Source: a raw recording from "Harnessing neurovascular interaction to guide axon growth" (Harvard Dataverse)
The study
The authors grow microvessels from human brain endothelial cells (hCMEC/D3) and brain vascular pericytes in a collagen/hyaluronan hydrogel inside a microfluidic device, as a scaffold intended for spinal cord repair. No neurons or axons are described in this assay.

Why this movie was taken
It is one of many barrier-assay recordings, made at several stage positions with or without 10 U/mL thrombin, to measure dye entry into lumens. Here the file name says static (read as grown without flow) and names no thrombin. 4-kDa FITC-dextran is perfused through the gel, outside the vessels; pump rate and perfusion onset are unrecorded. Culture is day 5, per the paper. Grey is 488 nm fluorescence: GFP pericytes and dextran share this channel, endothelial cells are unlabelled, and dye-excluding cells or lumens would look dark. It is a single confocal plane, 0.82 µm/pixel, 59 frames 61.1 s apart (0 to 59.0 min; time 0 is frame 1), smoothed and shrunk, fixed contrast, gamma 0.7, not registered. An abrupt view change at frame 28 is an inferred sample or focus shift. Drift can move cells out of plane, and the field need not contain a lumen. No structures are labelled.

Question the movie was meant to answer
How does dextran fluorescence change over time in the gel and, if any are in view, inside microvessel lumens?

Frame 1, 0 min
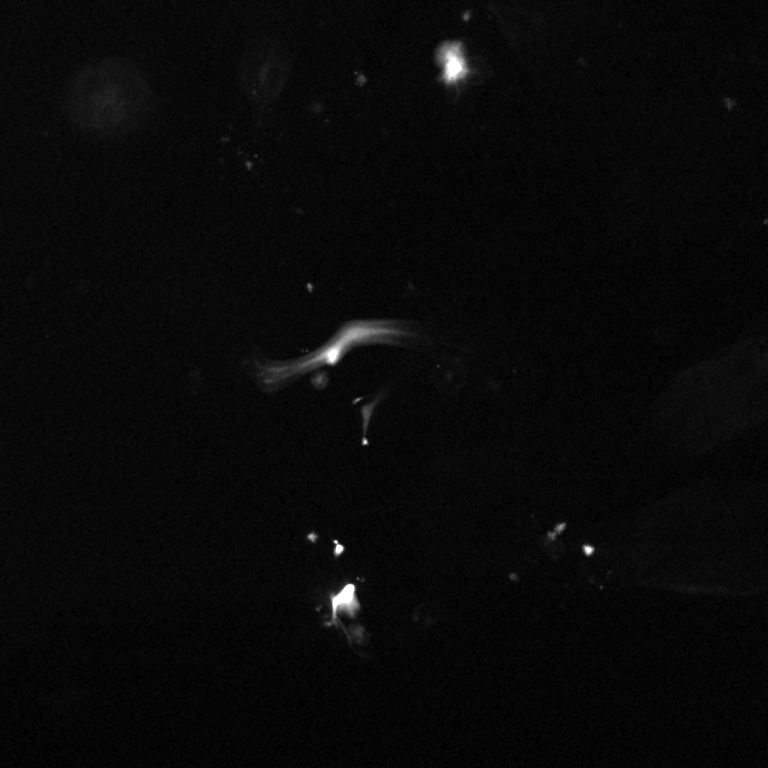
This gel holds a brain-type microvessel culture in which hCMEC/D3 endothelial cells can assemble into tubes and pericytes settle along them. In brain capillaries, endothelial tight junctions restrict passage between cells, and pericytes help maintain that barrier. The assay delivers 4-kDa FITC-dextran outside the vessels. A dextran this small should diffuse readily through a hydrated collagen/hyaluronan matrix, so a tight wall would leave a lumen darker than the gel, while a leaky wall would let it fill. This culture was grown without flow, and no thrombin is named, so it probably reports baseline permeability.

At present the gel is almost black, so little detectable dextran has reached this plane, and the signal is mostly cellular GFP. One pericyte lies stretched into a long, bent, streaked body with a frayed end, a spread shape that fits adhesion to matrix or to an unlabelled vessel. Other bright cells are compact, one with fine processes; they may be rounded, poorly spread or cut end-on by the plane. The small bright specks are probably cell fragments or vesicles. Very faint broad outlines at one side could be thin or out-of-focus cells, or vessel borders. Without dye in the surrounding gel, a lumen cannot yet be recognised, nor its barrier judged.

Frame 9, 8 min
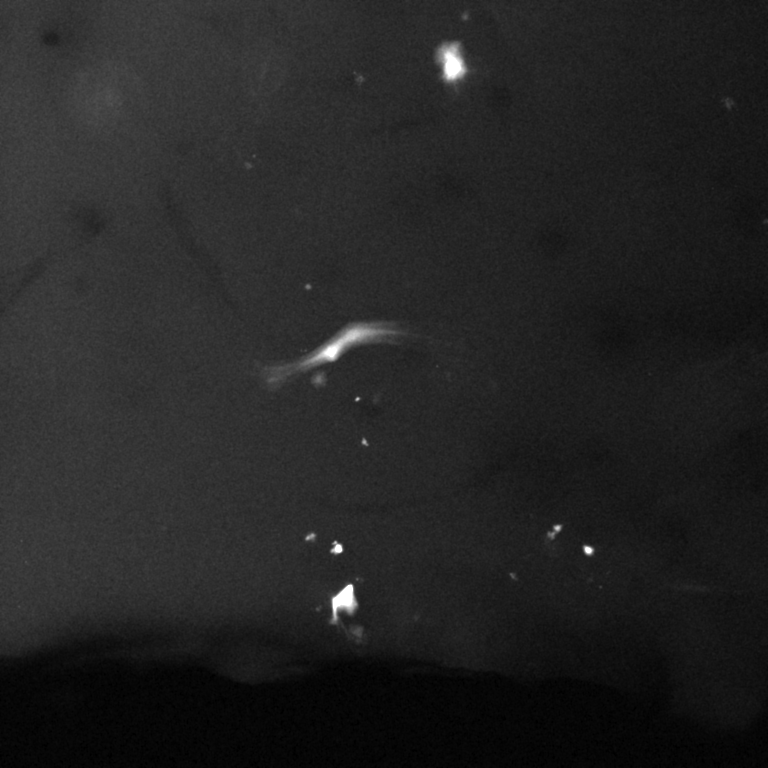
Dextran has now reached this plane and is loading the gel. The matrix starts to brighten on one side within the first minute or two and clearly by 3 min. The side with the faint broad outlines reaches the same level about four minutes later, so dye probably enters from the opposite side. Diffusion plus some pressure-driven flow through the gel would fit this speed.

The dye reveals what excludes it. Small dark spots and thin, curved dark lines are probably unlabelled endothelial cells or slender cords, too narrow to show a lumen. The large region beyond the lowest pericyte stays almost black behind a sharp, wavy border. It could be a wide lumen whose endothelium holds back dextran, but a gel edge or device wall would look similar, so tightness is not yet shown.

The long pericyte keeps its place, and its frayed end only loses contrast as the gel brightens around it. The small branched GFP cell really changes. Its lower stalk goes first, its body drops to the level of the gel between about 4 and 5 min while the arm toward the long pericyte briefly brightens, and by 8 min little GFP is left. Neighbouring cells stay bright and sharp, so drift of the whole field, bleaching or rising background do not explain this. The cell probably withdrew along its own axis or tipped out of the plane. Loss of GFP through a torn membrane is less likely, because a faint dye-excluding spot remains where its body was.

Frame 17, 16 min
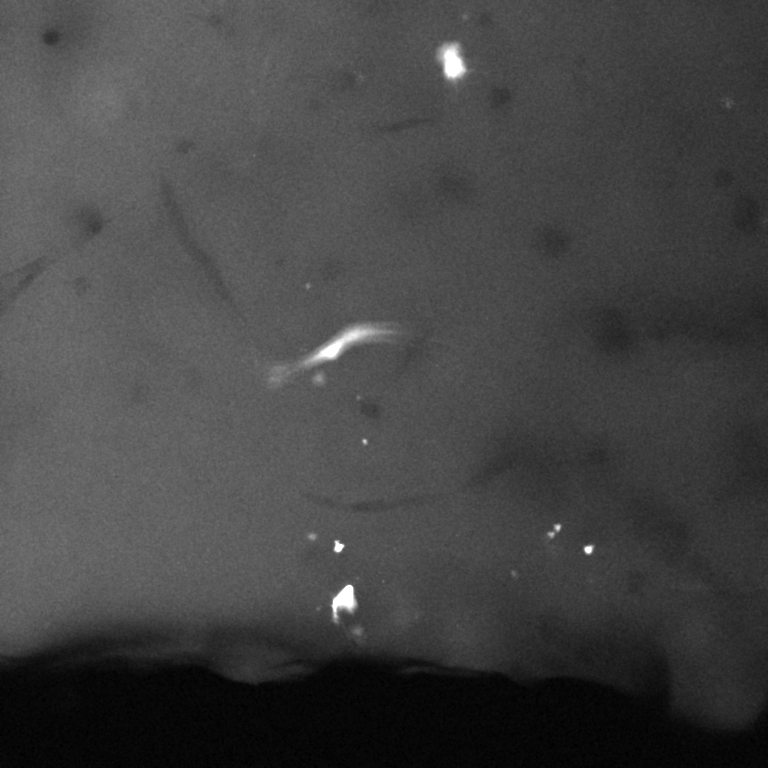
Dextran keeps loading the gel without a plateau, brightening it steadily from 8 to 16 min. The same side remains brighter, so supply still outpaces equilibration across the field.

The rising dye silhouettes more cells. Tapered dark spindles, round spots and a long, thin curved strand sharpen without moving, as expected if dextran fills the matrix around cells already there. Intact plasma membranes largely exclude dextran on this timescale, so their darkness shows cell bodies or cords, not a working endothelial barrier. No distinct wall enclosing a lumen is resolved in them.

The large region past the lowest pericyte stays nearly black while the gel against it brightens. A tight lumen would do this, but so would a solid wall or dye-free fluid being renewed. The layered, lobed border looks more like a gel edge.

The long pericyte holds its position. Its frayed end blends further into the background, with a faint dark smear beside it, so fading contrast or focus drift still fits better than retraction.

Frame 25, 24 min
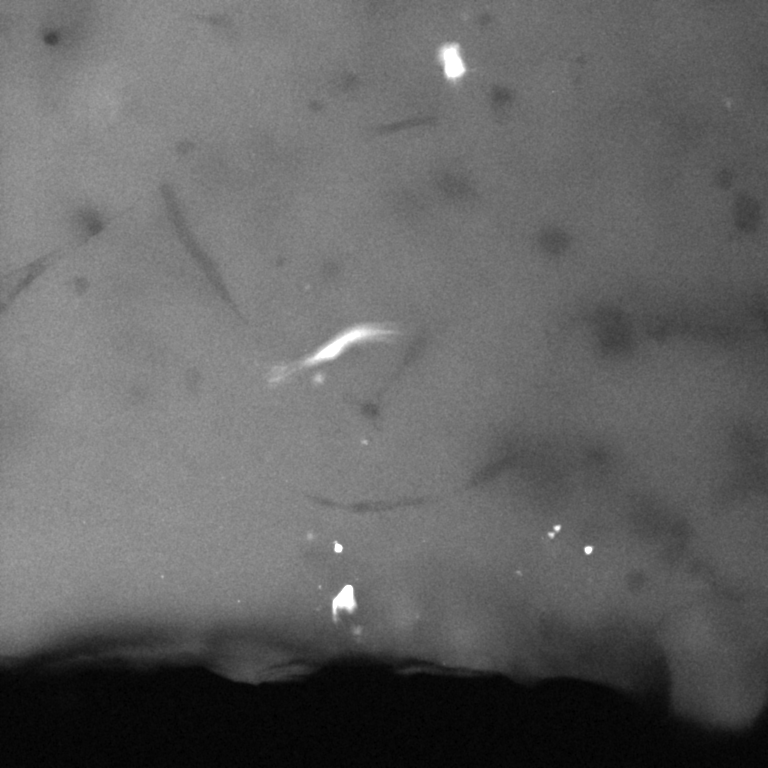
Dextran keeps accumulating throughout the gel from 16 to 24 min. The far side is catching up, so the field looks more even, but the rise has not stopped. Tiny specks near the lower border appear progressively farther from the dye-rich side; if these are the same particles, they travel at roughly 35 µm/min and fluid is moving there, perhaps through a loose or open space.

The added dye outlines more dye-excluding cells. The faint smear beside the long pericyte sharpens into a thin dark strand reaching toward a dark round body with fine processes. That body sits where the small branched GFP cell lay in the first minutes, and the strand follows the line of that cell's arm. It may therefore be the same pericyte with little GFP left in this plane, although an unlabelled endothelial cell or sprout at the same spot would look alike. Darkness alone does not identify the cell type, and contact with the long pericyte is unproven. The long pericyte keeps its frayed end, which argues against retraction.

The broad, blurred dark patches on the far side brighten along with the gel. They could be out-of-focus cords or vessels, but without a resolved wall this does not measure leak. The large region beyond the fixed border remains nearly black, so a gel edge or device wall still fits best.

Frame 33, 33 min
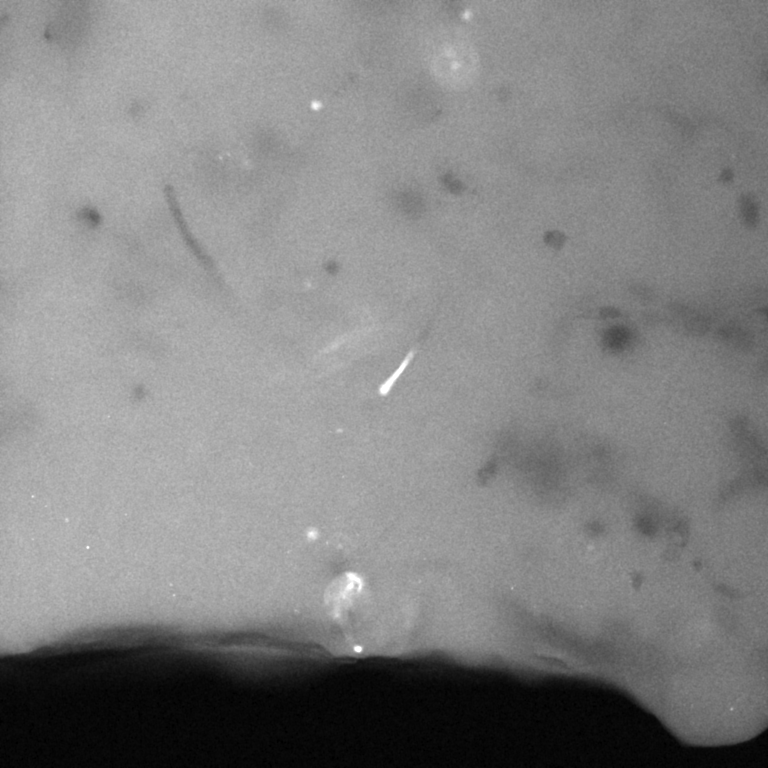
Dextran keeps loading the gel, but most of the apparent cell change here is a jump to another depth between 26 and 28 min. Many cells change within one frame interval, too fast and too coordinated for migration or death. The compact pericytes turn into pale, ring-like discs, which fits defocus rather than swelling, and the long pericyte fades to a blur. The curved strand is lost, while the dark spindle persists, so it probably spans both depths.

The new depth shows a club-shaped, GFP-bright process where the dark strand beside the long pericyte lay, with a dark tail continuing from it. GFP on this line supports reading the strand as part of a pericyte, although a pericyte overlapping another cell in depth would look the same. The GFP-bright part lengthens markedly, from about 30 to 50 µm between 28 and 33 min, with its blunt lower end fixed. At several micrometres a minute this would be very fast outgrowth. Specks and dark cells elsewhere lose contrast quickly over the same minutes, so a tilted process coming into view as the sample settles after the jump is likelier.

Dextran rises gently after the jump and looks more even, but the step itself cannot be read as faster entry. The dark region stays nearly black with a reshaped border, consistent with a sloping gel edge. No lumen wall is resolved.

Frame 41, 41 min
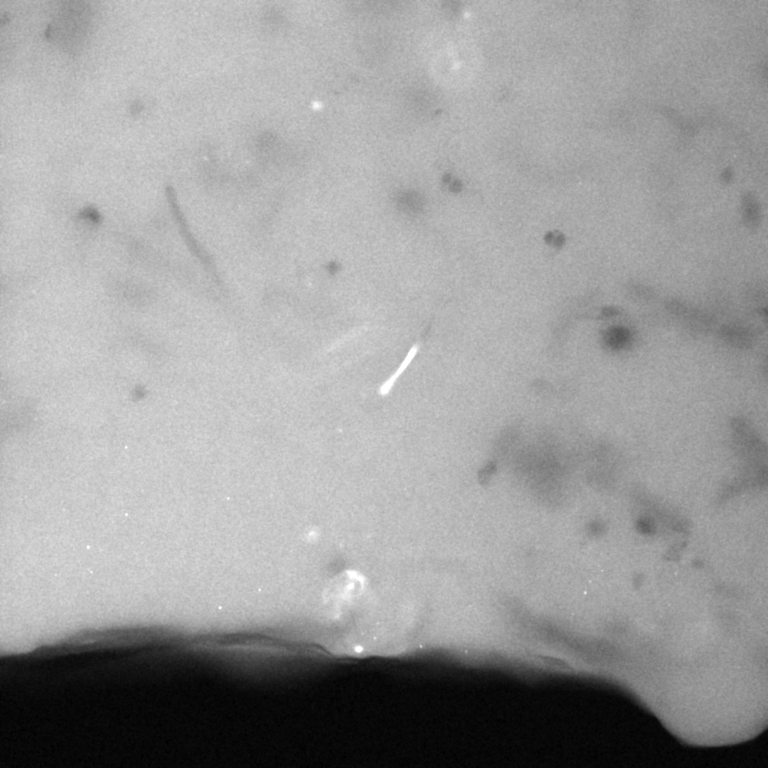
Dextran is still accumulating from 33 to 41 min, with the whole gel brightening smoothly and no plateau. Supply to this plane therefore still exceeds loss. The far side rises too but remains dimmer, so equilibration is incomplete.

The dye-excluding cells stay in place and dark. Two compact ones now show paired or clustered lobes, perhaps small groups of cells. The GFP-bright pericyte process keeps its lower end fixed while its upper end becomes brighter and thicker, advancing along the dark tail more slowly than before. Extension is possible, but this slowing and the lobes sharpening over the same period favour settling focus. The compact pericytes fade against the gel mainly because rising dextran reduces their contrast.

Tiny specks now travel through the lower part of the gel in one direction, away from the dye-rich side and along the border, at about 20 to 40 µm/min, while a few stay put. Brownian motion has no preferred direction, so fluid is probably carrying these particles, perhaps along loose paths, with some caught in matrix. The same flow would help carry dextran. The large region beyond the fixed border remains nearly black, and no lumen wall is resolved, so barrier tightness remains untested.

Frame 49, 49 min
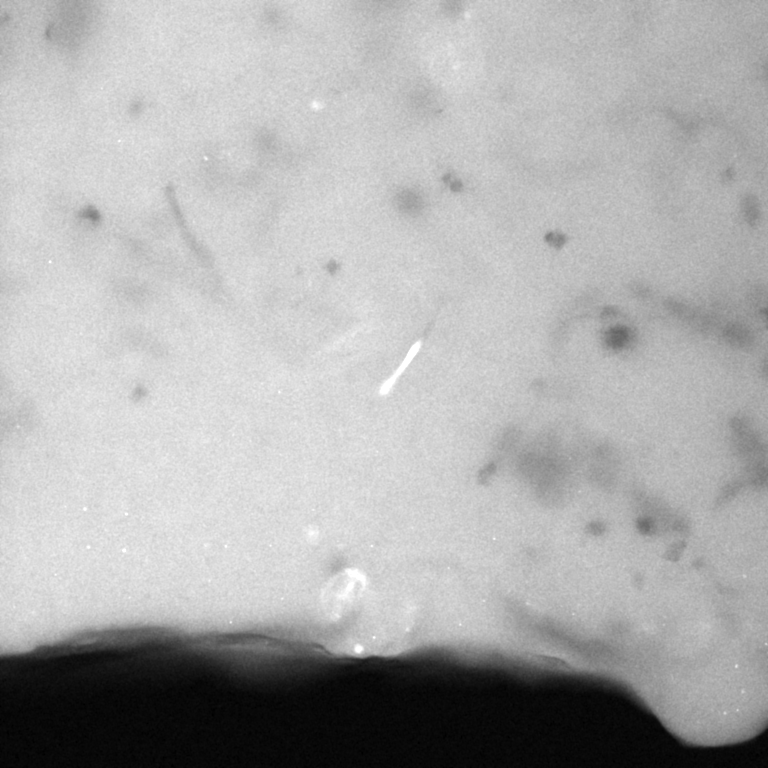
Dextran is still accumulating in the gel, with a gradual rise across the field from 41 to 49 min and no clear plateau. The far side remains slightly dimmer, so dye is still not evenly distributed.

The long dark spindle loses contrast and its lower part fades, while compact unlabelled cells nearby stay dark. This could be dye entering a narrow lumen or a cell with a damaged membrane, but the spindle is leaving focus more plausibly: one small dark cell becomes crisper while a lobed cell loses its separation. Slow drift or gel settling would produce such opposite changes.

The GFP-bright pericyte process again reaches marginally farther along its dark tail, with its lower end fixed. Slow extension remains possible, but drift along a tilted process would look the same. More specks appear at changing positions, consistent with continuing fluid transport. The dark region and its border hold steady, and no lumen is resolved to test the barrier.

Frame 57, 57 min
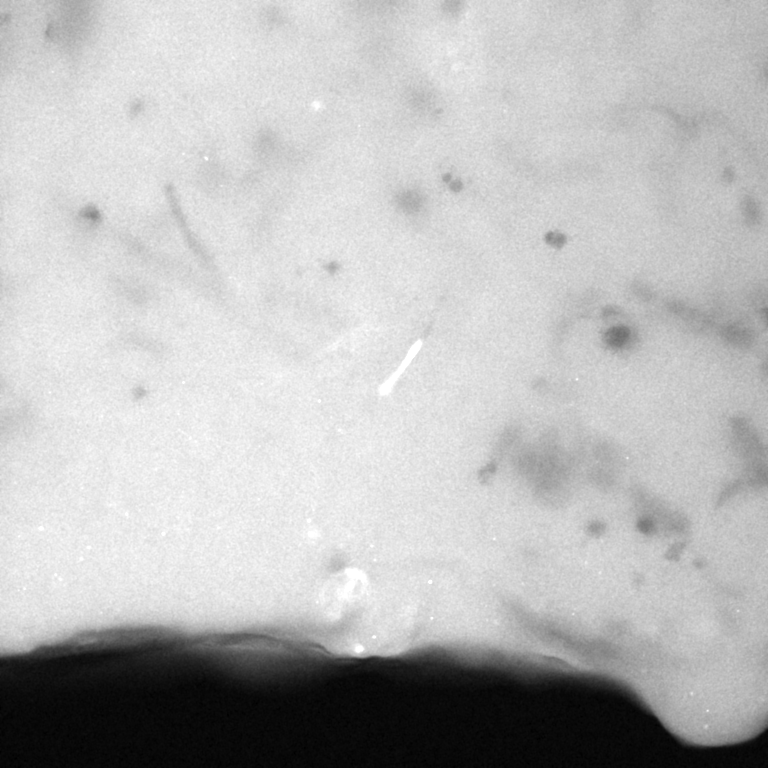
Dextran is still entering faster than it leaves this plane, so the gel rises gradually from 49 to 57 min without a clear plateau. The gel on the dye-rich side stays brightest and the far side lags, so the field has not equilibrated after almost an hour.

The dye-excluding cells hold position and stay dark. The long spindle goes on losing contrast slowly, by about a tenth against the gel, while the broad dark patch and the paired cell keep theirs. Its depth below the gel stays about the same as the gel brightens, so light from its place rises with the dextran. Slow loss of focus would do this, and dye slowly entering a narrow lumen or a damaged cell cannot be excluded, but no wall is resolved to support either.

The GFP-bright pericyte process barely advances, so sustained extension has little support. Bright specks change place from frame to frame, mostly away from the dye-rich side as before, so fluid is probably still carrying particles through the lower gel. Their number there shows no clear increase.

The region beyond the border remains nearly black, as a gel edge or device wall would. With no lumen resolved, this field reports dextran loading of the gel, not endothelial permeability.

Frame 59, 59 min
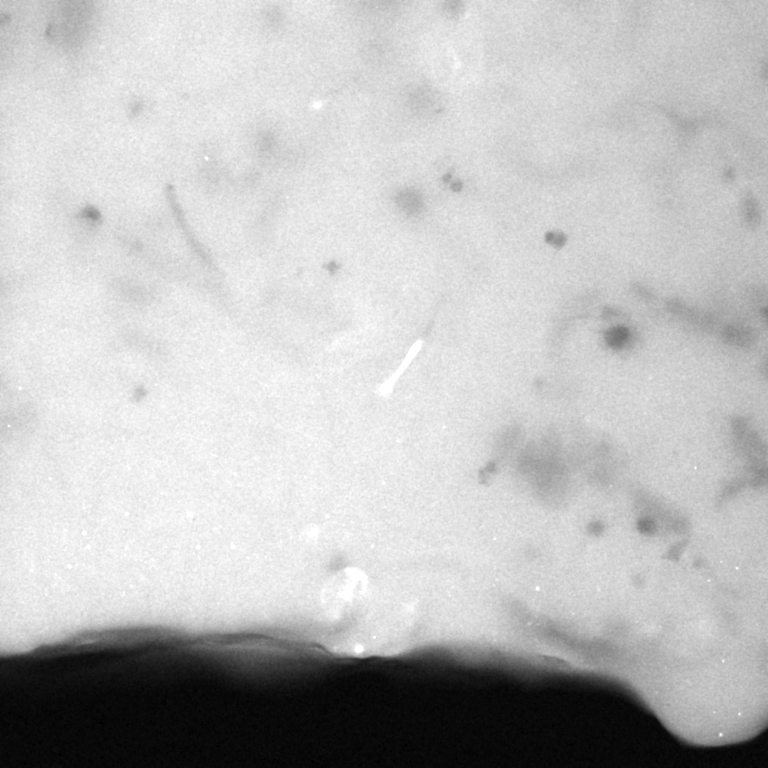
Dextran is still loading the gel in these last two minutes. The whole field gains about 1% of full scale per minute, as it has over the preceding several minutes and far above the frame-to-frame flicker, so the hour ends without a plateau. The side where dye probably enters remains brighter, with the far side at about four fifths of its level, so the gel probably ends the hour still unequilibrated, although uneven illumination could account for part of that difference.

The dye-excluding cells stay in place and dark, and none changes detectably in outline or contrast over two minutes. The GFP-bright pericyte process stops at the same point along its dark tail. Its lower end looks slightly broader, which rising background and focus could explain.

Specks change position within the rounded bulge of the gel border, so fluid may still move there, though no common direction shows in so short a time and Brownian motion could contribute. The black region does not fill. With no lumen resolved, the hour shows dextran entering gel around dye-excluding cells and leaves endothelial tightness untested.

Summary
This gel holds a day-5 culture of unlabelled brain endothelial cells and GFP pericytes, while 4-kDa dextran enters from outside any vessels. At 0 min the matrix is almost dye-free and mainly pericyte GFP shows, including one long, spread cell. Dextran brightens the gel clearly by 3 min and keeps accumulating to 59 min, although the rise per minute over the last ten minutes is about half of its peak. One side stays brighter throughout: the far side climbs from about a third to about four fifths of it. Specks travel away from the bright side at about 20–40 µm/min, so flow probably adds to diffusion. In water, 3-kDa dextran diffuses at about 130 µm²/s (PMC3821608), which would take roughly 25 min to cross this 630-µm field, similar to the specks' transit time.

As dye fills the matrix, spindles, strands and compact cells appear as dark shapes, because intact membranes largely exclude dextran. A small branched GFP cell loses its signal within the first 8 min while its neighbours do not, and a dark body then shows at the same place. Between 26 and 28 min a jump in depth replaces many cells at once and brings a GFP-bright process into view. Afterwards the cells hold position, and their small changes fit settling focus better than migration or death. The black region beyond the lower border never fills, and is probably outside the gel.

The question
This movie answers partly. Dextran fluorescence in the gel rises from near black at 0 min, through grey at 16 and 33 min, to nearly white at 49 and 59 min, always highest on the probable entry side, with no plateau. The depth jump between 26 and 28 min breaks the curve, so the rates before and after it should be fitted separately. Gamma distorts the displayed slope, but the late gel is almost entirely below saturation, so the continued rise is real.

The lumen half is not answered. No frame resolves a lumen with a wall, and the dark spindles may be solid cells or cords. Endothelial permeability cannot be measured here, and nothing shows a tight or leaky barrier.

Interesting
1. A small branched GFP cell loses its GFP between about 4 and 8 min. A dark strand and round body later occupy its place (24 min), and a GFP process with a dark tail lies on the same line at the new depth (33–59 min). These could all be one tilted pericyte that withdrew or shifted as fluid arrived, or a pericyte overlapping an endothelial sprout. A companion static recording shows a similar stretch of GFP process fading within minutes and turning dark, so dark shapes need not be endothelial. The process lengthens from about 30 to 65 µm, but it slows as the focus settles, so growth is poorly supported. Z-stacks from before dye entry, with an endothelial marker such as CD31, would test this.

2. Many dye-excluding cells remain compact and separate, and some look paired (49 and 59 min). They may be endothelial cells that failed to join vessels, pericytes with little GFP, or recently divided or dying cells. Exclusion of dye suggests intact membranes in most, with moderate confidence; their identity and fate are guesses. CD31, Ki-67 and caspase staining, with a viability dye, would separate these.

3. Bright specks cross the lower gel mostly in one direction, away from the dye-rich side (clearest at 33–41 min). They could be vesicles, debris or dextran aggregates. A shared direction makes flow likelier than Brownian motion, though motion inside the border bulge is too irregular to judge. Faster imaging with the pump on and off, and tracer beads, would measure the flow and its share of dextran delivery.

